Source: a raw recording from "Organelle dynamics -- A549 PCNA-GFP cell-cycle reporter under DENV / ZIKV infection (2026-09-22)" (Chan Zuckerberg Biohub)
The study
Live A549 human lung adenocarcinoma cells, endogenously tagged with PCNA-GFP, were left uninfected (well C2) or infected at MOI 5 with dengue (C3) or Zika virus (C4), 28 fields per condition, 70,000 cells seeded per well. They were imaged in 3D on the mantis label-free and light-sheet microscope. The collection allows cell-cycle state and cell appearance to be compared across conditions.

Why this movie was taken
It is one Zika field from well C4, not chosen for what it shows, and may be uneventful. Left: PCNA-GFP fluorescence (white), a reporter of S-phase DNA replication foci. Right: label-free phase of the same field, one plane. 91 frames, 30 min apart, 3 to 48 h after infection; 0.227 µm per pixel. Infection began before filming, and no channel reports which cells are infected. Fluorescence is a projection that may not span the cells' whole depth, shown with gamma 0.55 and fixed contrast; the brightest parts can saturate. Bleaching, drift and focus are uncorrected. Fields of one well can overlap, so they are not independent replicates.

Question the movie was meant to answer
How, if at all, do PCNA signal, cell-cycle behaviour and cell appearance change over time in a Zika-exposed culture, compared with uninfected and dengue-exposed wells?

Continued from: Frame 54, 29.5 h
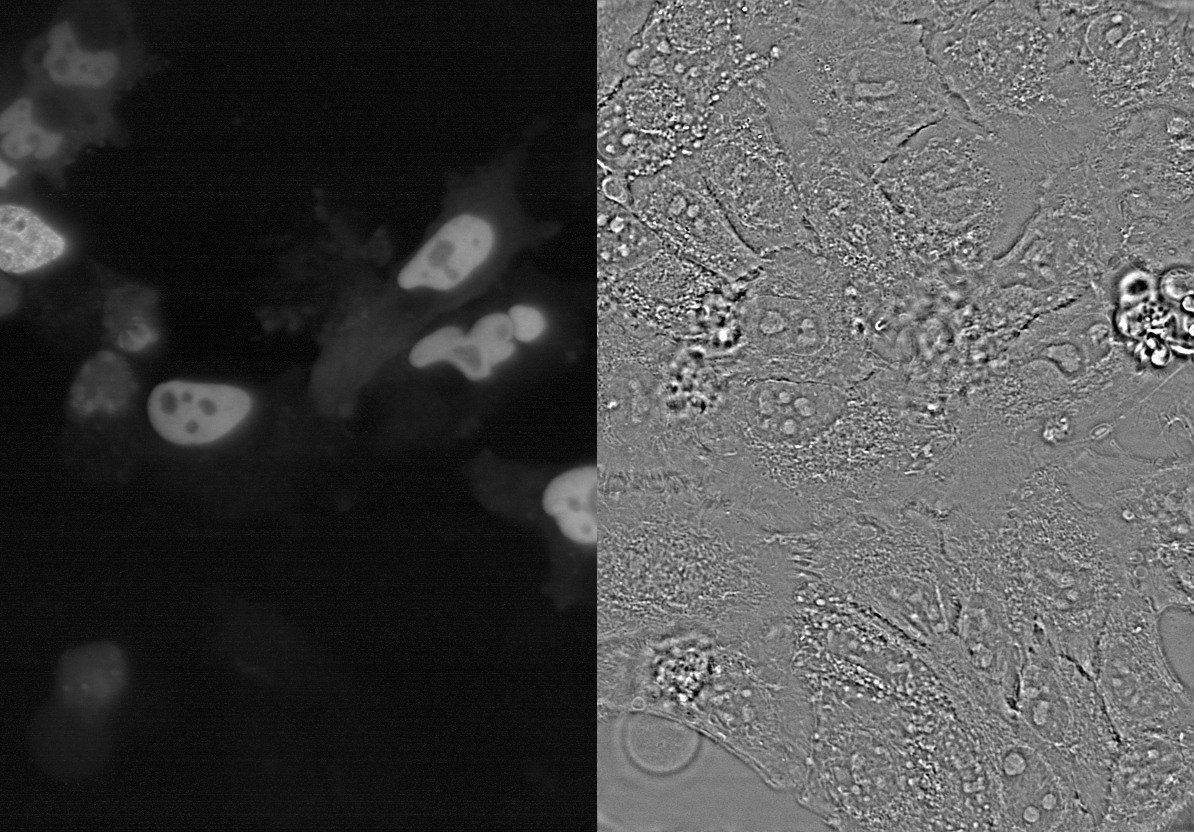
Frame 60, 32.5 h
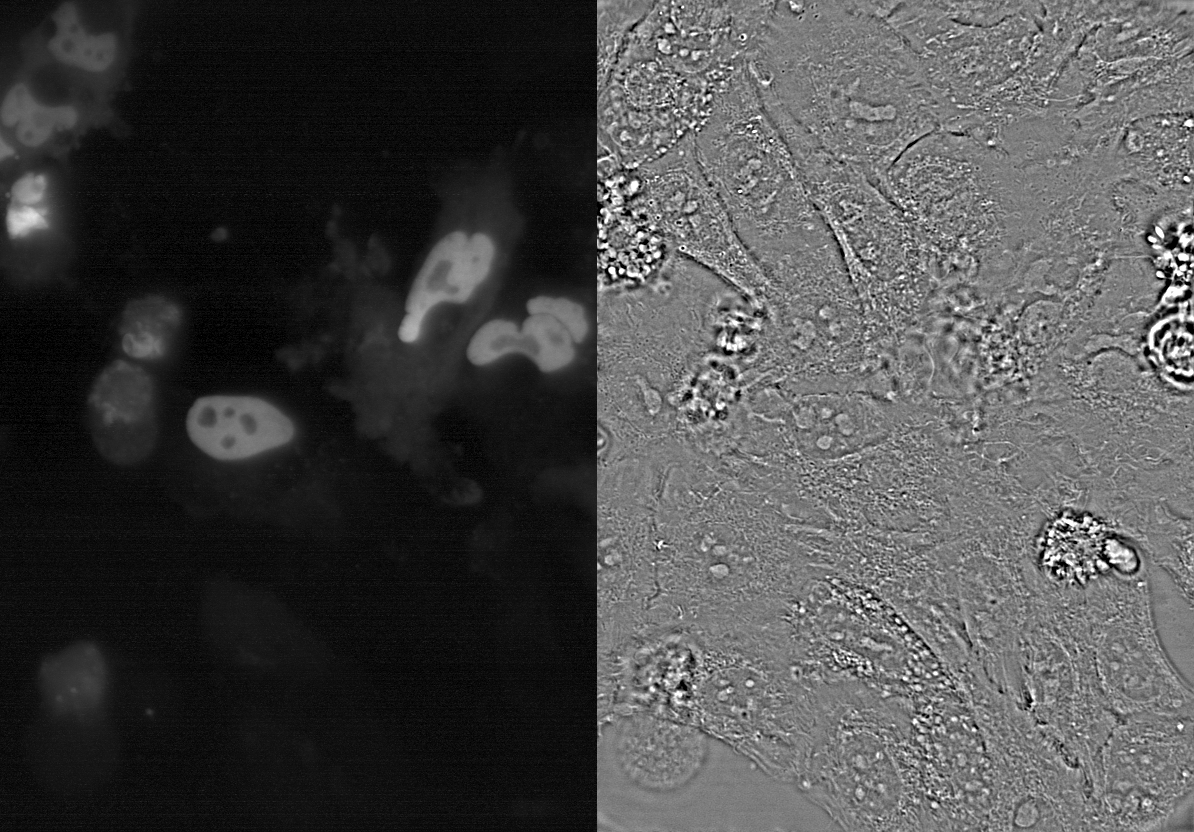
The edge nucleus's cell dies without ever leaving S phase, while another cell completes mitosis. The edge nucleus keeps PCNA foci through 32.0 h, 15 hours after they were first seen; by 32.5 h it has collapsed into compact, very bright bodies and the cell into a dense cluster of blebs. This abrupt change strongly suggests apoptosis, with caspases driving chromatin condensation and actomyosin contraction. Stalled forks could explain both the long S phase and the death, but nothing here reports stalling. Zika breaks DNA in neural progenitors, yet γH2AX staining found no such breaks in A549 cells at 24 h (PMC9606669), so that link is weak. A weakly labelled cell near the free edge also contracts from 32.0 h and is blebbing by 32.5 h, probably another apoptosis.

In contrast, a weakly labelled cell loses its nucleoli by 29.5 h, holds two separated bands, probably anaphase chromosomes, at 30.0 h, and by 31.0 h the area again holds nuclei with nucleoli.

Nuclear deformation spreads to the upper adjacent smooth nucleus, which clefts at one end from about 31.0 h and extrudes a PCNA-filled knob by 32.5 h. Its neighbour's herniation is now a broad lobe. Neither has visibly leaked.

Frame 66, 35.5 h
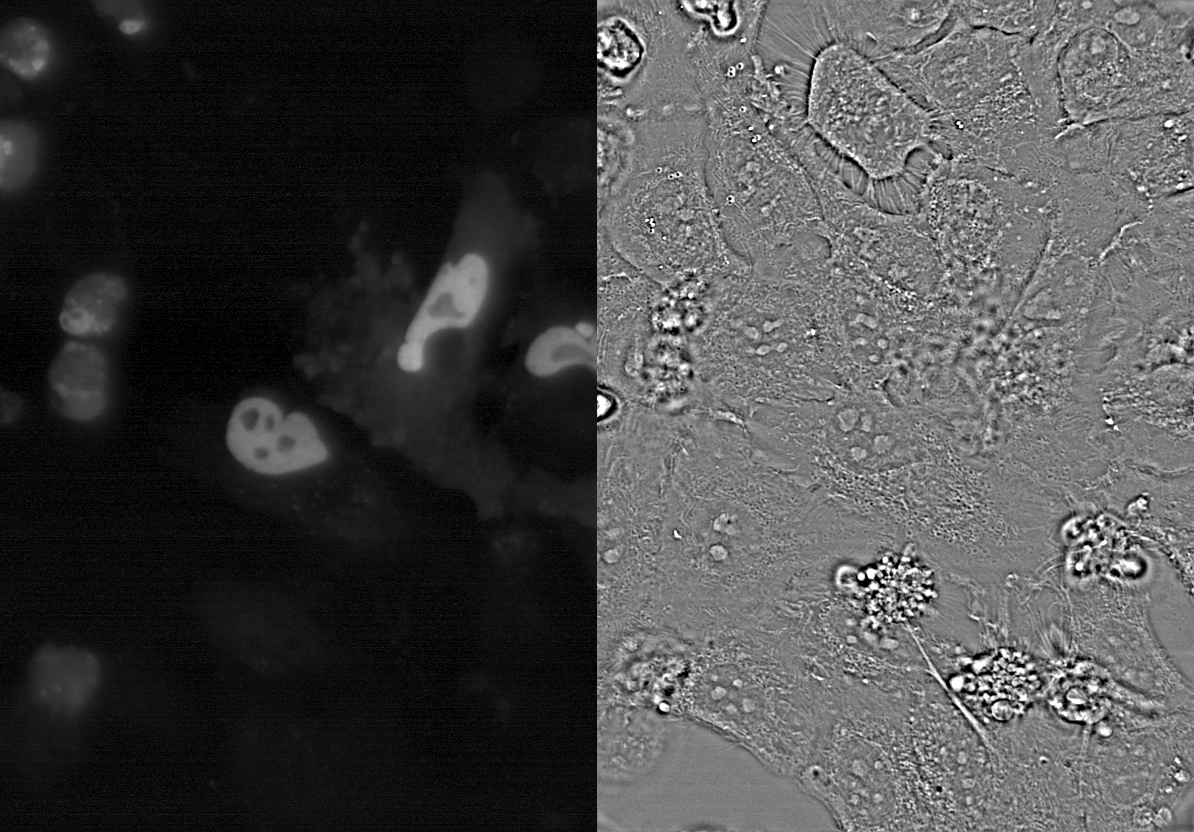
Cell death accelerates, yet division continues. The kidney-shaped nucleus's cell left two daughters at the edge, and both now die: their lobed, PCNA-positive nuclei curve around large rounded areas of cytoplasm, the first cell blebs at 33.5 h and the second at 34.0 h, and by 35.5 h only compact remnants are left. In other work, Zika replication vesicles in A549 cells gather on one side of the nucleus inside a vimentin cage (PMC13288479); such a mass could indent nuclei, but nothing here marks it. Near the free edge, a weakly labelled cell breaks into blebs at 34.5 h and compacts. The granular cytoplasm beside it, still spread at 35.0 h, becomes two blebbing masses by 35.5 h, leaving a taut fibre. Late Zika infection could explain the clustering, but so could signals from dying neighbours.

Beside the dead pair, a weakly labelled cell divides: at 33.0 h it has drawn in on retraction fibres, at 33.5 h a furrow separates two daughters, and by 34.0 h both are spreading with nucleoli. Another cell contracts at 35.5 h, with its outcome open.

The isolated smooth nucleus, regular at 32.5 h, acquires a deepening cleft from about 33.5 h. The neighbouring nucleus keeps its knob. Both retain PCNA without replication foci, so no lasting envelope rupture is evident.

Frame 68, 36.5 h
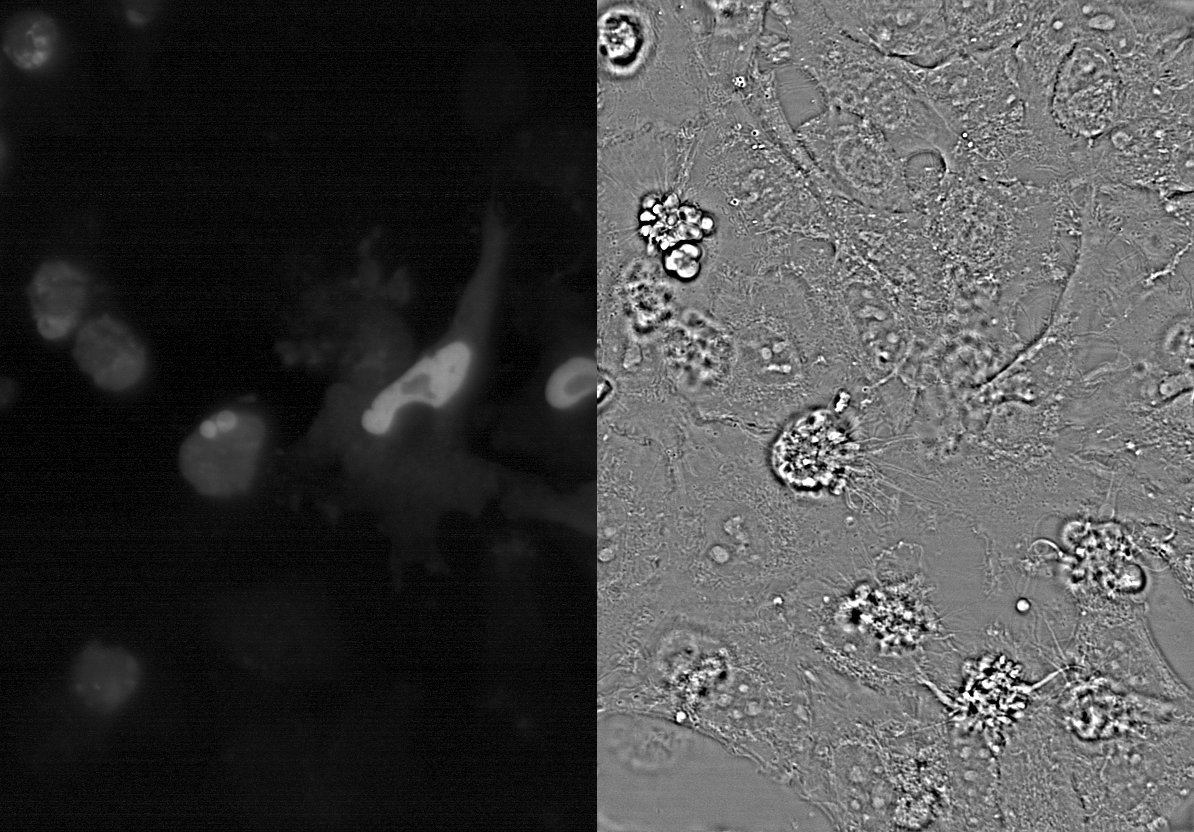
The isolated smooth nucleus's cell now dies without having visibly replicated in 33 h of filming. Its deeply cleft nucleus is intact at 35.5 h; by 36.0 h it has collapsed into a crumpled, bright mass inside a rounded, blebbing cell. By 36.5 h PCNA-GFP is diffuse through the body, with only a few bright globules left, so nuclear containment has failed while the cell still holds much of its protein. This fits apoptosis and strengthens nuclear lobing as a forerunner of death here, though not as its cause. A weakly labelled cell above the dead pair, still spread at 36.0 h, is also a cluster of blebs by 36.5 h.

The contracting cell left open at 35.5 h probably divided: two smooth, rounded bodies appear at 36.0 h, and the area has respread by 36.5 h. Death and division therefore still coexist.

The knobbed nucleus keeps its PCNA without foci, while its cell narrows behind and spreads forward, consistent with migration.

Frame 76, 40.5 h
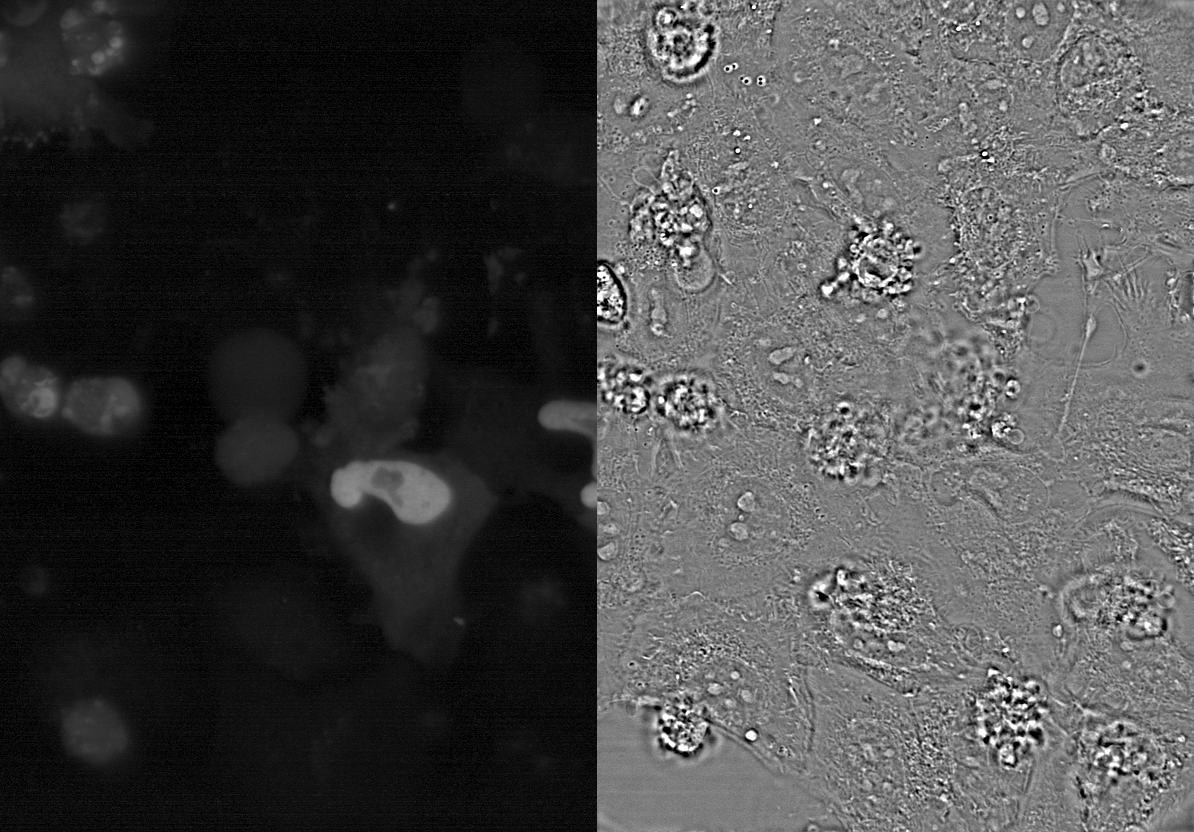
The isolated smooth cell passes from apoptosis to secondary necrosis much faster than the earlier dead pair. By 37.0 h, half an hour after its nuclear containment failed, a PCNA-filled bubble swells from the body and the sharp phase rim is lost. The bubble is large by 38.0 h and the bright globules have vanished, so PCNA trapped in nuclear fragments has probably dispersed. Water entry probably lifts membrane off the failed cortex; gradual dimming suggests dilution or slow leakage rather than sudden rupture.

Beside it, the knobbed cell lives and migrates. Its long rear process thins, then by 39.0 h breaks into PCNA-positive beads, while a broad front spreads on the opposite side. The nucleus turns and its knob stays joined by a neck, without replication foci or visible leakage. Lobing therefore does not guarantee rapid death.

An upper weakly labelled cell, still spread at 39.0 h, is blebbing by 39.5 h, probably in apoptosis. At the upper edge, a PCNA-positive cell spreads in beneath a drifting dead body; the bright globules there lie in the corpse's fragments and are not replication foci. No clear division is visible, though many flat cells keep nucleoli.

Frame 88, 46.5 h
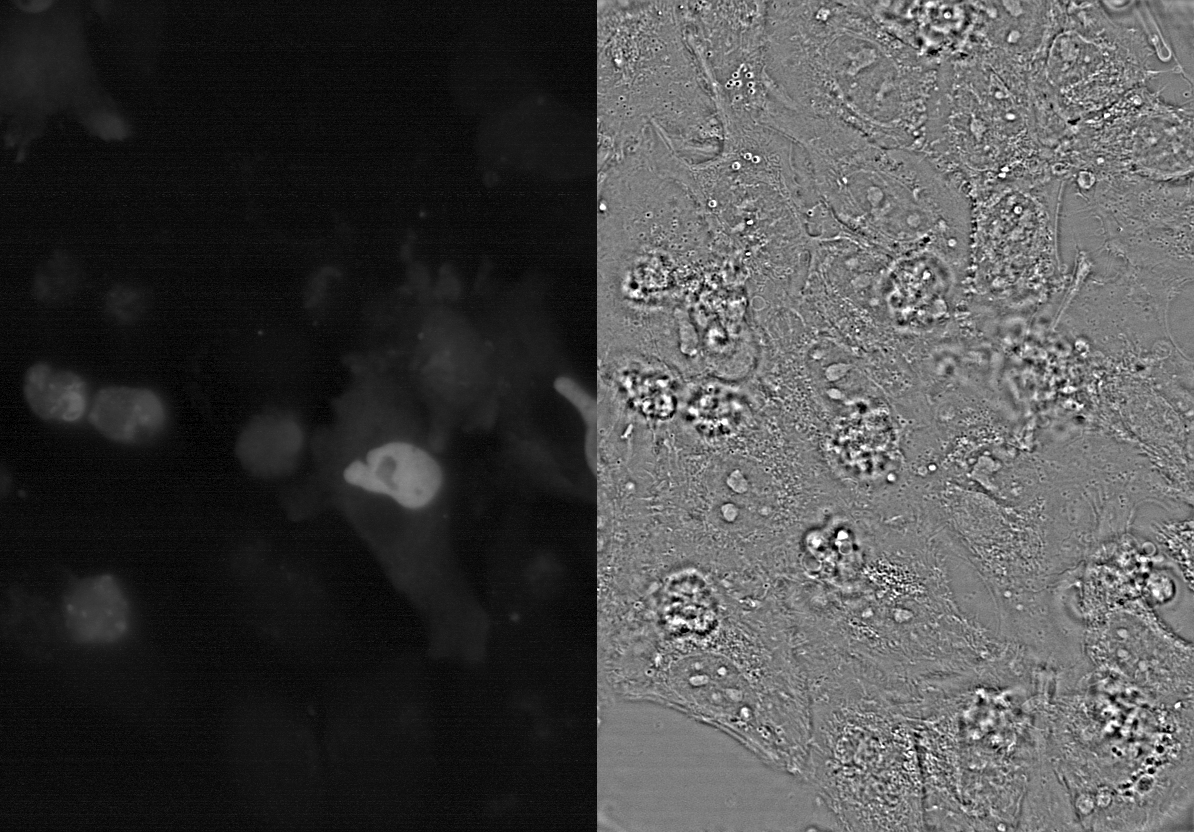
The knobbed cell survives and probably reverses its migration, while its sister's nucleus deforms further. From about 42.5 h the knobbed cell pushes a lobe out on the side that had been its rear, and its former broad front narrows to a tail by 46.5 h, as when actin assembly shifts to a new leading edge. Its nucleus becomes more compact and its knob tapers, suggesting changed cytoskeletal load. Sustained nuclear PCNA without foci shows no lasting rupture or S-phase entry. At the field edge, the nucleus with the earlier herniation is drawn into a curved, two-armed shape by 44.5 h, with granular cytoplasm in the bend. It too stays PCNA-bright, so even severe deformation is compatible with hours of survival.

The isolated dead cell's bubble fades out between 41.5 and 42.5 h while its body dims little. Its membrane has probably failed, leaving retained PCNA in poor exchange with it.

The upper blebbing cell compacts into a sharp-rimmed sphere by 41.5 h, then loses that rim around 45.5 h, consistent with apoptosis followed by secondary necrosis. A new blebbed body appears at the upper border at 45.5 h. Flat neighbours with nucleoli persist, but none clearly divides; Zika's role remains unresolved.

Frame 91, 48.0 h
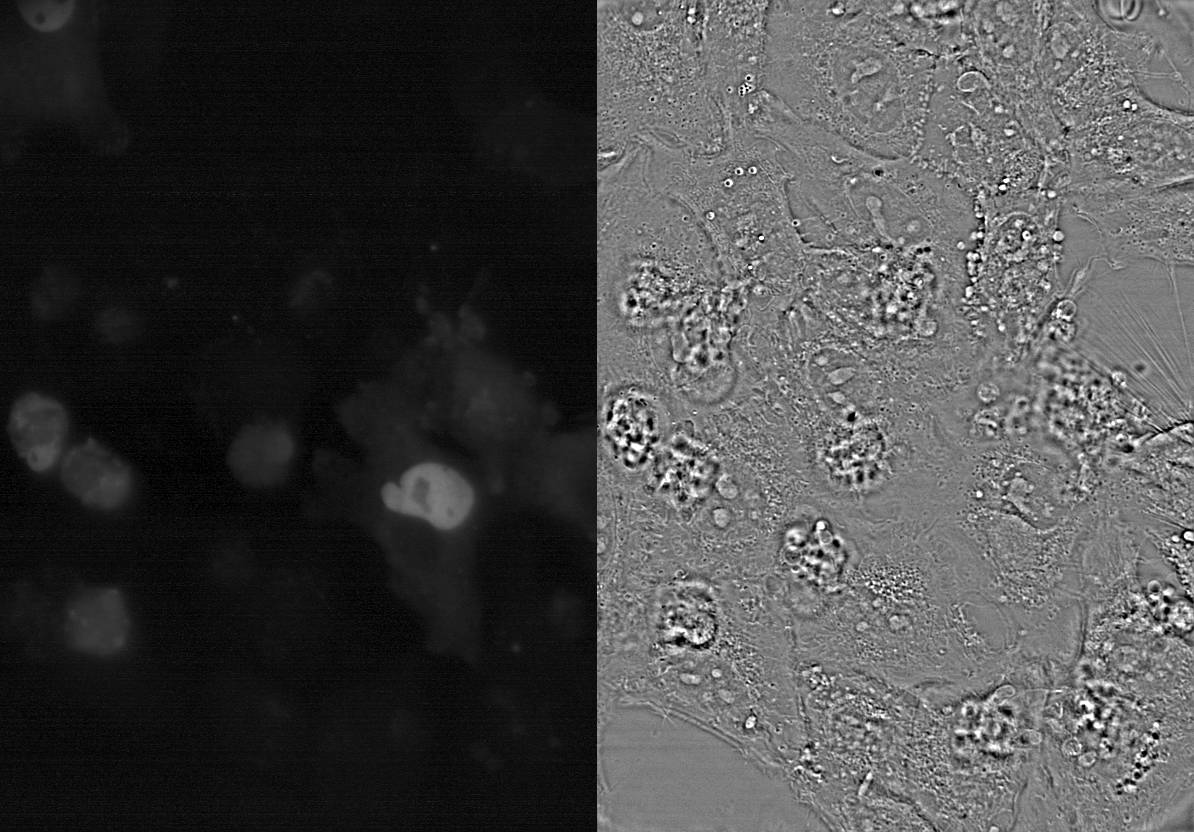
A weakly labelled cell near the lower free edge divides at 47.0 h, so mitosis remains possible after two days of Zika exposure. Flat and granular at 46.5 h, it is two rounded halves at 47.0 h, joined at a furrow and each holding a chromosome-like bar, as in late anaphase or telophase. By 47.5 h the area has respread, so cytokinesis probably completed, though earlier divisions show that respreading does not guarantee survival.

The knobbed cell also survives. Its tapered knob rounds up again behind its neck, suggesting reversible cytoskeletal load, and PCNA stays nuclear without replication foci, so neither S phase nor lasting rupture is evident. The dead pair shifts and turns, probably carried by living neighbours.

At the edge beyond the knobbed cell, a cell retracts by 48.0 h, leaving a fan of taut fibres. The deformed, PCNA-bright nucleus there is still in view at 47.5 h and gone at 48.0 h, so this is probably its sister cell pulling out of the field. Retraction could precede migration, mitosis or death.

The culture ends with division and death coexisting, and no marker shows which of these cells are infected.

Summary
PCNA, the replication clamp, forms foci at active replication sites in S phase and disperses when DNA synthesis ends. Early cells completed this cycle. A giant cell's paired nuclei finished S phase by about 8 h and lost their envelopes together by 10.0 h, so they probably shared cytoplasm. Its irregular division left unequal nuclei and probable micronuclei, and its lobes died around 18 and 20 h. Three other replicating nuclei finished S phase and divided by 12.5, 14.0 and 18.0 h.

Apoptosis-like death was recurrent from 18 h, and took the daughters born at 12.5 and 18.0 h. Cells contracted and blebbed, then many swelled and dimmed as membranes probably failed. A nucleus with foci from 17.0 h died at 32.5 h without leaving S phase, and a smooth nucleus that never visibly replicated died at 36.0 h. Weakly labelled cells kept dividing alongside, at about 21, 23, 24, 30, 33.5, 36 and 47 h. Nuclear lobing became common among PCNA-bright cells, yet the two daughters born at 14.0 h, both with herniated nuclei, lived to at least 47.5 h.

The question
Death rose and visible replication stopped, but mitosis did not. Deaths were repeated from 18 h (20.0, 32.5 and 35.5 h frames), remnants were widespread by 48.0 h, and no replication foci were seen after 32.0 h, when few bright nuclei were left. Total PCNA-GFP fell to about 40% of its early level. In three uninfected fields it was roughly stable or rose, some nuclei still had foci at 48 h, the sheet became confluent and few cells died; bleaching or light exposure alone is therefore an unlikely cause. A second Zika field and the one dengue field examined also accumulated dead cells and lost PCNA signal. Infection is thus a plausible driver, not specific to Zika, but each condition is one well and no channel shows which cells are infected.

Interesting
1. Nuclear lobing preceded several deaths, including the isolated cell's at 36.0 h, but it is not a reliable death signal: two herniated cells survived here, and lobed nuclei in an uninfected field replicated and their cells went on living. Lamina weakening, cytoskeletal load or a mass of replication vesicles beside the nucleus, as described in Zika-infected A549 cells (PMC13288479), could deform it. Score lobing blind in all wells, and stain lamin, vimentin and viral envelope protein.

2. One nucleus kept replication foci for 15 h and died in S phase. Replication stress could explain both; so could a slow cycle ended by an unrelated death. An uninfected nucleus appeared to keep foci for about 11.5 h, and Zika did not cause double-strand breaks in A549 cells in one study (PMC9606669), so I am confident of the persistence but doubt a direct viral stall. Pulse EdU, stain γH2AX and phospho-RPA, and compare S-phase durations between wells.

3. Most PCNA-bright cells died or left the field, while weakly labelled cells still divided. High tagged expression might lower fitness, but bright cells thrived in the uninfected fields and weakly labelled cells died here too, so any effect may need infection. The sample is small. Compare survival by initial PCNA-GFP intensity across wells, with untagged cells.

